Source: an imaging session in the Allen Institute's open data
# Gaze picks the cells and running sets their strength in layer 2/3 of mouse visual cortex

For two and a half minutes a mouse watched the same twelve photographs go round in a loop. Nothing on the screen changed from one loop to the next. Yet every several seconds, one group of neurons in its visual cortex fell quiet and another took over. Later the first group came back. The switches followed sideways flicks of the eye, many no larger than ten degrees.

This mouse moved its eyes often and alternated between sitting and fast running, so the effects of the two acts can be told apart. Gaze largely decided which cells answered a picture. Running decided how strongly they answered. When there was nothing to see, running quietened the population, apart from about one cell in a hundred that became much more active.

## The circuit and the experiment

Layer 2/3 of primary visual cortex receives signals from the eye by way of the thalamus and layer 4, and passes its output to higher visual areas. Each of its excitatory cells responds to a small region of the visual field, its receptive field. Local inhibitory cells, and inputs that report movement and arousal, adjust those responses.

The recording comes from the Allen Institute's V1 Deep Dive project. A 19-week-old female mouse, head-fixed but free to run, viewed a screen for about 50 minutes with no task. Her excitatory neurons carried the calcium indicator GCaMP6s. Six planes, 146 to 226 µm deep, were each imaged six times a second. They held 1,563 cells, counting once any cell that appeared in several planes. "Activity" here means firing estimated from calcium signals, in relative units.

The screen showed drifting gratings, either full-screen or in a 30° patch, as well as small flashed squares, photographs and a repeated 30 s film. There were two long stretches of plain grey, the second inferred from a gap in the stimulus record. The mouse ran for 31% of the time, in 53 bouts with a median length of 16 s.

The basic visual properties were ordinary. Full-screen gratings drew selective responses from 53% of cells, the patch from 45%, a set of 118 photographs from 50% and the film from 54%. The squares revealed a receptive field in 34%, and 63% of those preferred dark to light. With gaze allowed for, well-defined fields were about 9° wide at half height, the size of one square. The patch evoked 1.5 times as much activity as the full screen at rest and 1.8 times as much during running, the usual sign of suppression from the surround.

## A small eye movement hands a photograph to different cells

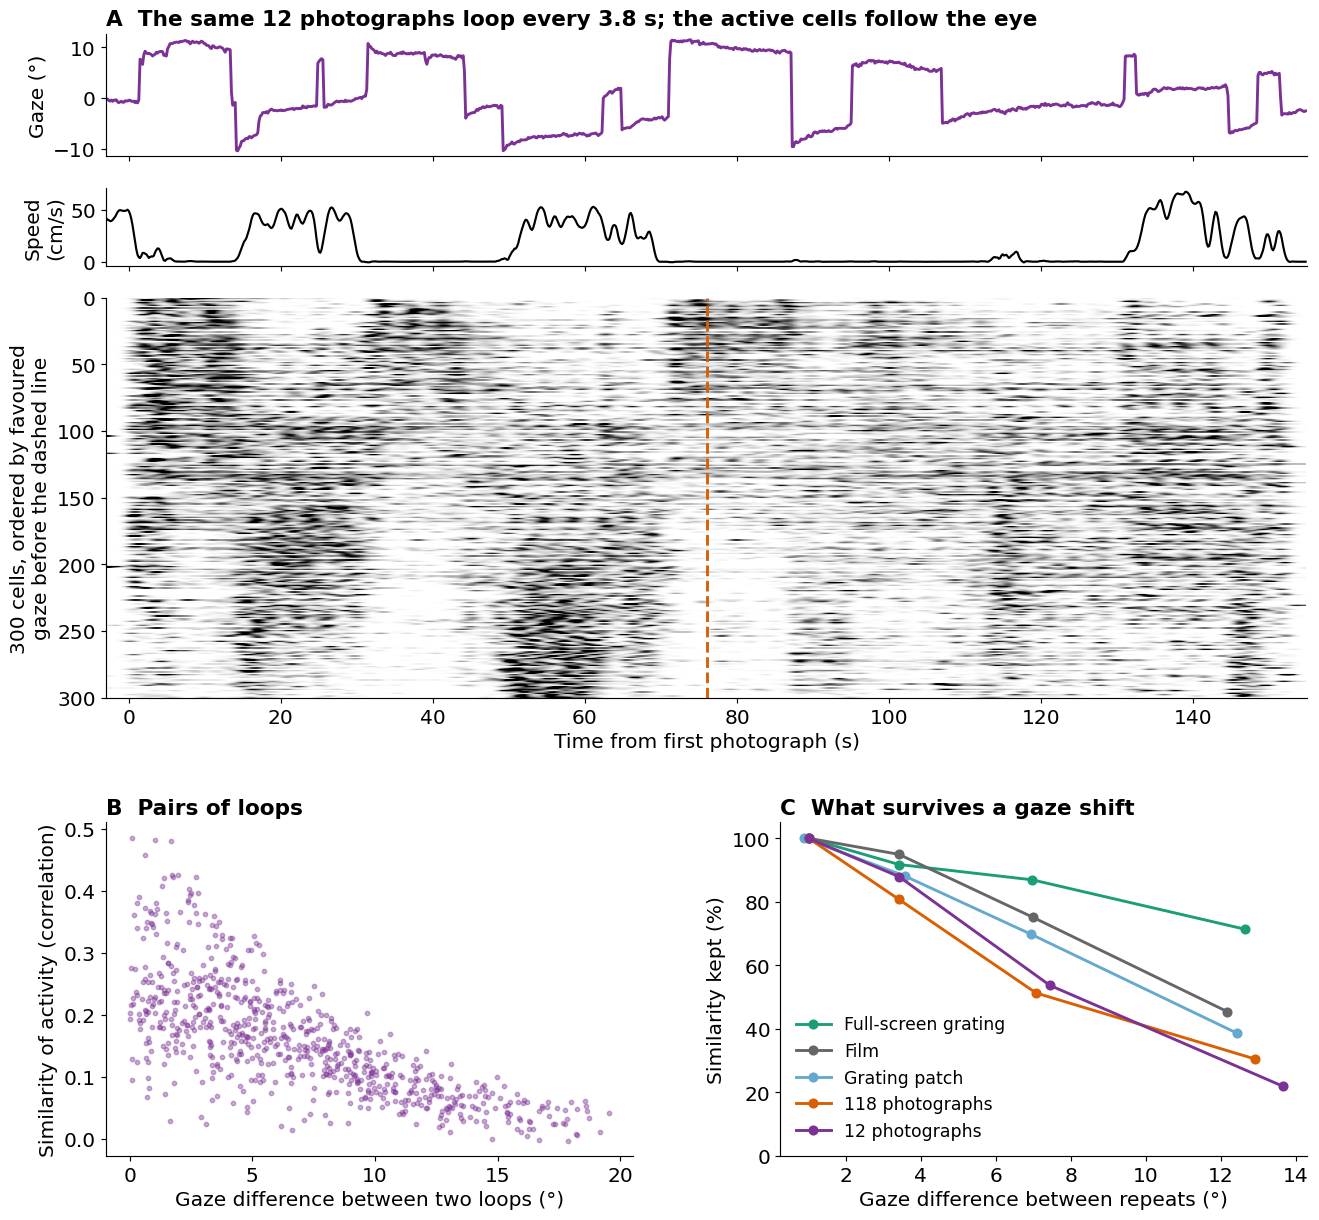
The eye made 219 clear rapid movements, or saccades, during the session. Their median size was 7°, and gaze stayed within a 16° horizontal range for 90% of the time. These are small movements, but they are comparable to the width of a receptive field.

The loop of twelve photographs ran 40 times, always in the same order. When gaze on two loops agreed within 2°, the patterns of activity across cells and pictures had a correlation of 0.24. The value is modest because each picture lasted only 0.3 s and single responses are noisy. When gaze differed by more than 10°, the correlation fell to 0.07. Of the 50 cells most active for a picture, 55% were again in the top 50 on other repeats at the same gaze. Only 27% were after a 13° shift. Total activity at rest was nearly equal at the two eye positions, so the cells were trading places.

The code was not simply drifting with time. Loops a minute or more apart were just as alike as others, again 0.24, provided the eye had returned to the same place. Gaze difference accounted for 53% of the variation in similarity between loops. Differences in running, eyelid opening, pupil size and elapsed time each accounted for 3% or less. Running did make responses more repeatable: two running loops at the same gaze correlated at about 0.4. But with the mouse sitting still, a gaze shift still cut similarity from 0.21 to 0.06.

This matters to any circuit that listens to these cells. Patterns learned at one eye position identified which of the twelve pictures was showing 89% of the time at that position. At the other position they succeeded about 30% of the time, where guessing gives 8%. The information had not been lost: a readout trained on more repeats, across all eye positions, reached 93%. The cells' responses also revealed where the eye was pointing, with a median error of about 2°.

## Receptive fields travel with the eye

The likely mechanism is geometry. Receptive fields are fixed to the retina, so a saccade puts a different piece of the picture into each one. The fields mapped with squares did slide across the screen with the eye, and this sliding supplies the scale in degrees used here, uncertain by about a fifth. Allowing for it raised the share of cells with a detectable field from 34% to 41%.

Geometry also predicts that a pattern which is the same everywhere should be the least affected. Across gaze shifts of more than 10°, the stimulus-specific pattern kept 22% of its similarity for the twelve photographs and 31% for the 118 photographs. It kept 39% for the grating patch, 45% for the film and 71% for full-screen gratings. Part of that advantage comes from the gratings' longer duration, since their first 0.3 s kept only 55%.

The gratings give a sharper test. One stripe cycle passed each second, and the cells' activity rippled at that rate. If the eye moves along the direction of drift, the stripes should reach each receptive field earlier or later. The ripple shifted by 1.05 times the amount predicted from the sliding of the fields. For broad stripes drifting sideways, a typical saccade thus moved the response by about 0.3 s. For stripes drifting up or down, the shift was small, as it should be. Squares and stripes therefore reveal the same displacement. Both measures come from the cells themselves, however, so a partial compensation for eye position would have gone unnoticed.

One result does not fit pure geometry. About 5% of cells varied with gaze on the grey screen after allowing for running and pupil size, where 1% would be expected by chance. They may see the edge of the screen, follow posture or receive a true eye-position signal.

Gaze was itself tied to behaviour. Saccades came about eight times a minute around running and twice a minute at rest. At the end of 28 of 44 runs the eye moved to the same side, by a median of 8.5°, and it went the other way after only six. In other work, saccades in head-fixed mice accompany attempted head turns (Zahler and colleagues, eLife, 2021), so a habitual change of posture is a reasonable guess. Whatever its cause, a mouse that has just stopped running often sees a different image from the one it saw while running.

## Running strengthens visual responses and quiets the background

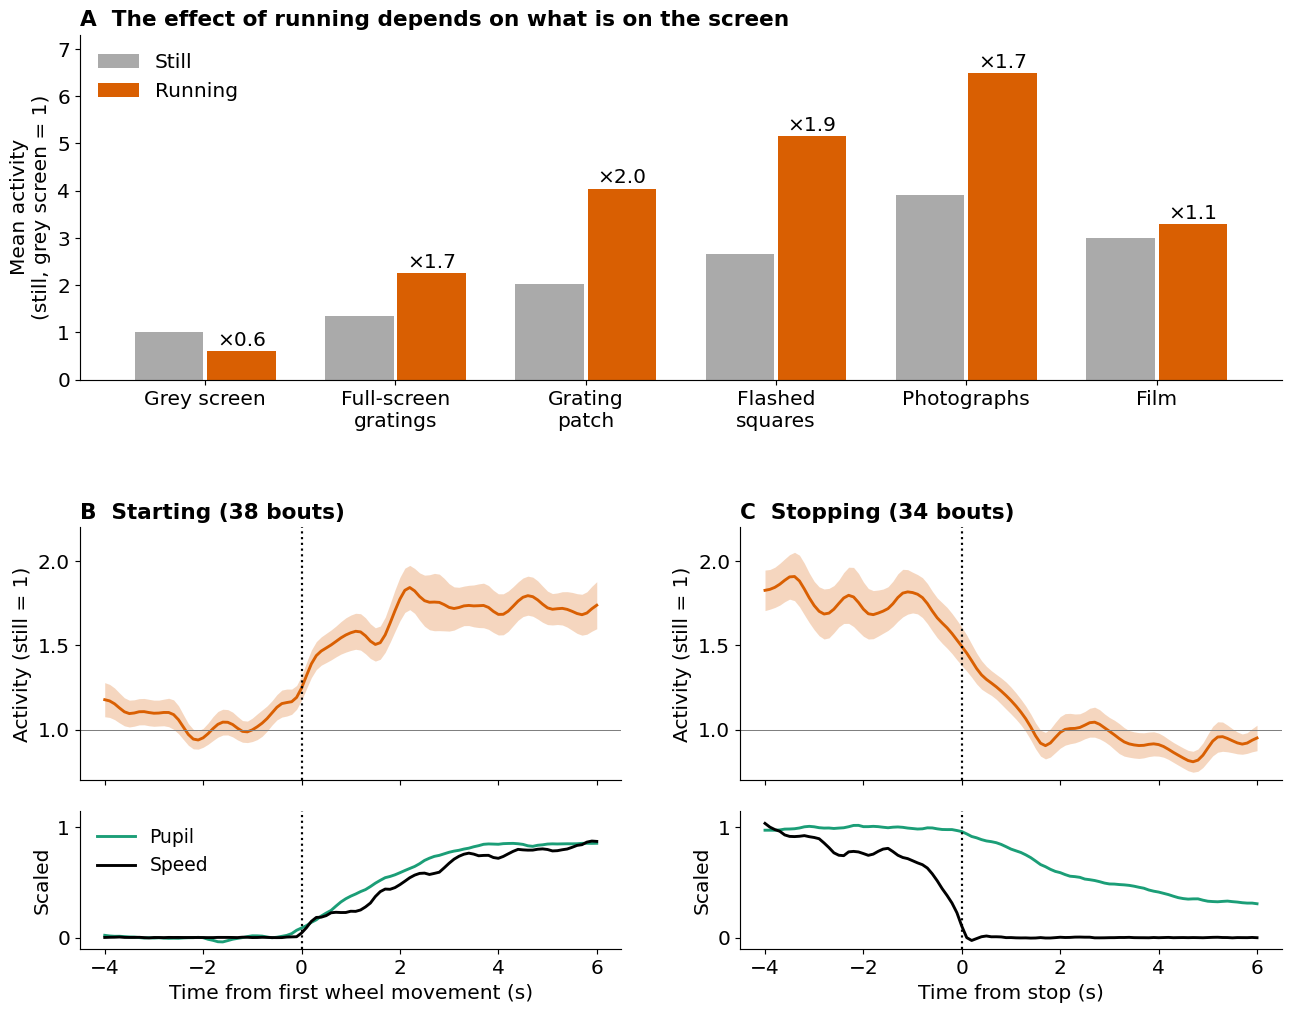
Running raised mean activity 1.7-fold during full-screen gratings and photographs, 1.9-fold during flashed squares and 2.0-fold during the grating patch. Eye position was not the cause, because the gains were 1.6 to 1.9 with gaze near its centre. Largely the same cells answered in both states. At similar gaze, patterns learned at rest identified the twelve photographs 96% of the time during running.

On the grey screen the effect reversed. Running lowered activity to 0.60 of its resting level (95% interval 0.55 to 0.68), and did so about equally in both grey periods. Across eight bouts, about a fifth of cells were reliably suppressed and 1 to 3% were excited. Leaving aside the exceptional cells described below, large calcium transients fell from 0.37 to 0.08 per cell per minute. The neuropil, the mesh of axons and dendrites between the cell bodies, dimmed too.

The two effects together widen the gap between seeing something and seeing nothing. Photographs evoked 3.9 times the grey-screen activity in the resting mouse, and 10.8 times in the running mouse.

The film was an exception, with a gain of only 1.1 (0.9 to 1.4). More than half of the running during the film came from one minute-long bout that brought no gain at all. The remaining bouts gave about 1.3. One session cannot say whether the film or that bout was unusual.

Other studies have found that the effect of running depends on visual context. Pakan and colleagues (eLife, 2016) saw excitatory cells enhanced during stimulation but largely unaffected in darkness. The suppression on grey here goes further. A plausible mechanism is that running increases both visual drive and inhibition, so that strongly driven cells gain and undriven cells lose. One candidate source is the inhibitory neurogliaform cell: a preprint reports that silencing these cells raises spontaneous activity during running (Huang and colleagues, 2024). Inhibitory cells were not recorded here.

## The gain arrives with the first step

The population gave no reliable warning that the mouse was about to run. Across 38 starts during visual stimulation, activity was flat until the last half second. It then rose by 11% of the resting level, with a standard error of 8%, which is within chance. In the first half second of movement it was up by 37%, and it reached its full running level after about two seconds. Single cells did no better at anticipating. Twenty-three appeared to rise in the second before a start, but arbitrary quiet moments yielded up to about 30.

The gain behaved much like a switch. Creeping at 1 to 5 cm/s already brought a 1.6-fold increase, and sprinting above 45 cm/s brought 1.7-fold, with a shallow peak of 2.0 in between.

It also followed movement more closely than it followed the pupil, the usual but sluggish index of arousal. One to two seconds after a stop, activity was back at its resting level while the pupil retained about two-thirds of its dilation. Within a shared range of pupil sizes, activity was 1.9 times the resting average during running and 0.96 times during rest.

These features suggest a fast signal that reports whether the animal is moving. Acetylcholine-releasing axons in visual cortex carry just such an on-or-off signal (Yogesh and Keller, eLife, 2024). However, stimulating them in that study strengthened responses in layer 5 and not in layer 2/3. The source of the gain seen here therefore remains open, and part of it may be inherited from the thalamus.

## Seventeen cells fire when the mouse runs and sees nothing

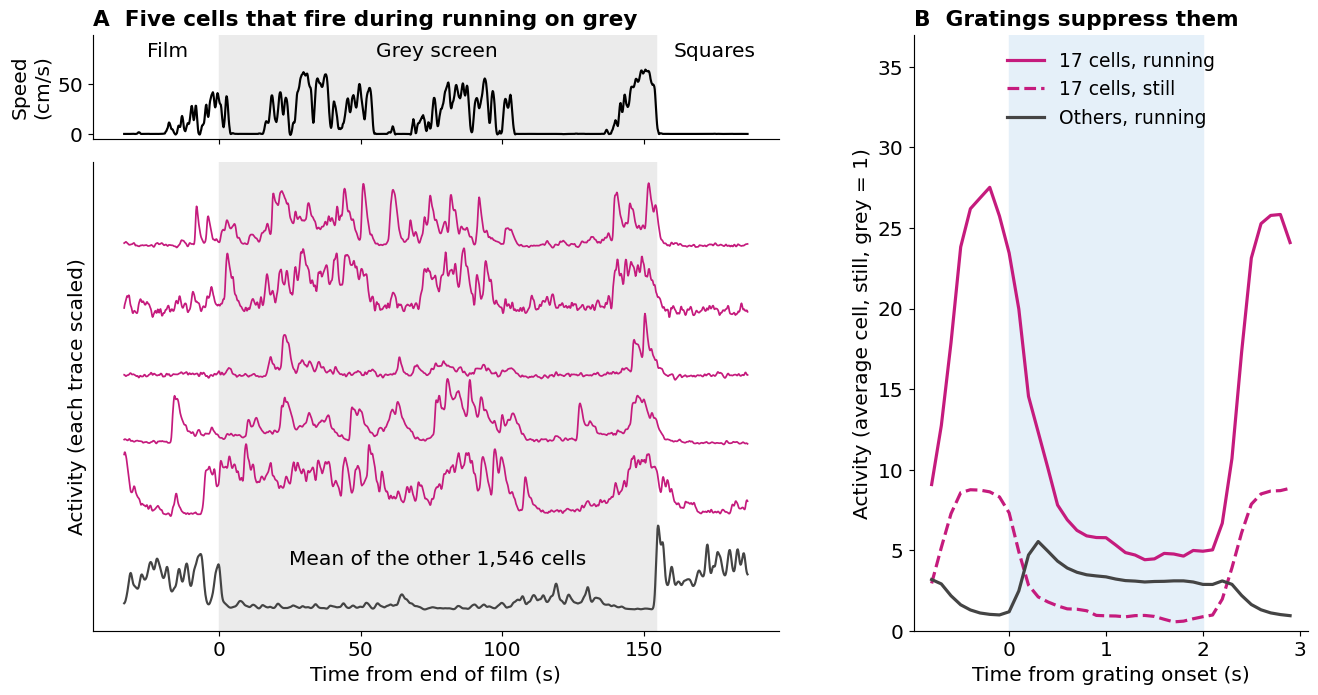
The most unusual cells were 17, or 1.1% of the population, that lay at the extreme of a continuum in their activity during running in the first grey period. They behaved the same way in the second grey period, about ten minutes later. Sixteen of the 17 were again more active during running, and the group's activity rose 3.9-fold. With their neighbours so quiet, these few cells produced 53% of the clear activity during that running, compared with 9% at rest. Counting the faintest signals too, many of them probably noise, lowers these shares to 13% and 2%.

Visual patterns turned them down. During running, a grating cut their activity by 80%, with 15 of the 17 decreasing, and they recovered within the one-second gap before the next grating. Unlike the general visual gain, their activity was graded with speed, doubling between a slow walk and a sprint. They did not announce a run in advance.

They were scattered through all six planes and had cell bodies of ordinary size. Contamination from their surroundings cannot explain them, because their own fluorescence rose during running while the nearby neuropil dimmed.

Excitation by movement combined with suppression by vision is the arrangement proposed for layer 2/3 "mismatch" neurons, which would signal that the animal is moving while the visual scene is not (Jordan and Keller, Neuron, 2020). These cells fit that description, but the evidence falls short of a prediction error. The screen was never coupled to the wheel. Gratings suppressed them at rest too, by 89%. Flashed photographs, which do not move, also lowered their activity. The simplest reading is that they are cells suppressed by contrast that also receive a speed signal. VIP inhibitory neurons have a similar profile (Millman and colleagues, eLife, 2020), so stray labelling of a few interneurons cannot be excluded, although the genetic label targets excitatory cells.

## Film and photographs favour unrelated sets of cells

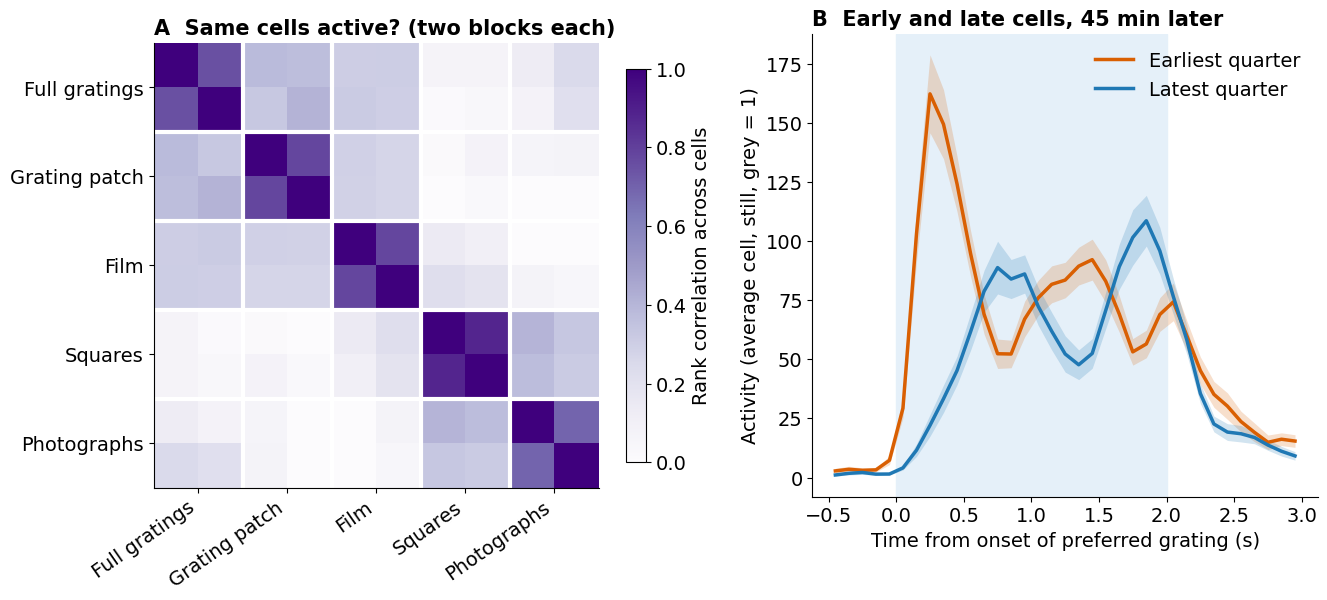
Almost every cell, 96%, responded selectively to at least one of the six stimulus sets, but only 2% responded to all six. For each kind of stimulus, the busiest tenth of the cells supplied roughly half of the activity.

Which cells were busiest depended on the stimulus. The ranking was stable between repeated blocks of the same kind, with correlations of 0.69 to 0.88, even across 45 minutes. Yet a cell's activity during the film said nothing about its activity during photographs (0.01), although both are natural scenes. Just 6% of the film's busiest tenth belonged to the photographs' busiest tenth, no more than chance would give. The two rankings stayed unrelated at rest, during running and with gaze centred. The preferences formed a continuum, and cells from its two ends were intermingled in the tissue.

The likenesses ran partly along a different line. The film's ranking resembled that for drifting gratings (0.37), and the photographs' ranking resembled that for flashed squares (0.40). Photographs had almost nothing in common with the grating patch (0.04). But they did resemble full-screen gratings (0.21), and at rest they did so as closely as the film did (0.33).

One explanation is that cells differ in their preference for abrupt change or smooth motion. Squares and photographs were replaced about three times a second, whereas gratings and film moved continuously. This is a guess, since the stimuli also differed in spatial content, and content matters: the opening and closing 15 s of the film agreed at only 0.38. Either way, a cell which looks silent under one kind of stimulus may be among the most active under another.

## The order of firing is repeatable, and partly set by the stripes

Among 373 cells with strong responses to full-screen gratings, the median cell reached half of its peak activity 0.36 s after onset. The middle 80% ranged from about 0.1 to 0.95 s. Early cells were still early 45 minutes later (correlation 0.59). The quarter that were earliest in the first block reached half peak at 0.12 s in the second, and the latest quarter at 0.51 s. Timing did not depend on depth within this 80 µm slab, once the apparent order of scanning, deepest plane first, was allowed for.

Such an order could be mistaken for activity passing along a chain of cells. But the early and late groups went on to alternate, about half a second apart, in time with the stripes. Much of the order probably reflects when a suitable stripe reaches each receptive field, which is also why gaze shifts it.

A difference remains over whole stripe cycles. Early cells were 19% less active in the second cycle than in the first, while late cells were 37% more active. Early cells were also somewhat more active during flashed photographs (correlation 0.21), a weak link to the proposed preference for abrupt change. Adapting input to some cells and slowly building recurrent excitation in others would produce this pattern. That is a guess, and the slow calcium indicator may exaggerate the build-up.

## What this session adds

These measurements describe one small volume in one mouse, and the links to behaviour are correlations. Within those limits, part of what looked like unreliability in layer 2/3 had an identifiable cause. The cells reported what lay on the retina, closely enough to register a shift of a few degrees. Running nearly doubled most of those reports and suppressed activity when the screen was blank. A photograph's identity survived an eye movement, but in largely different cells, so a circuit further on would have to learn each view or allow for gaze.

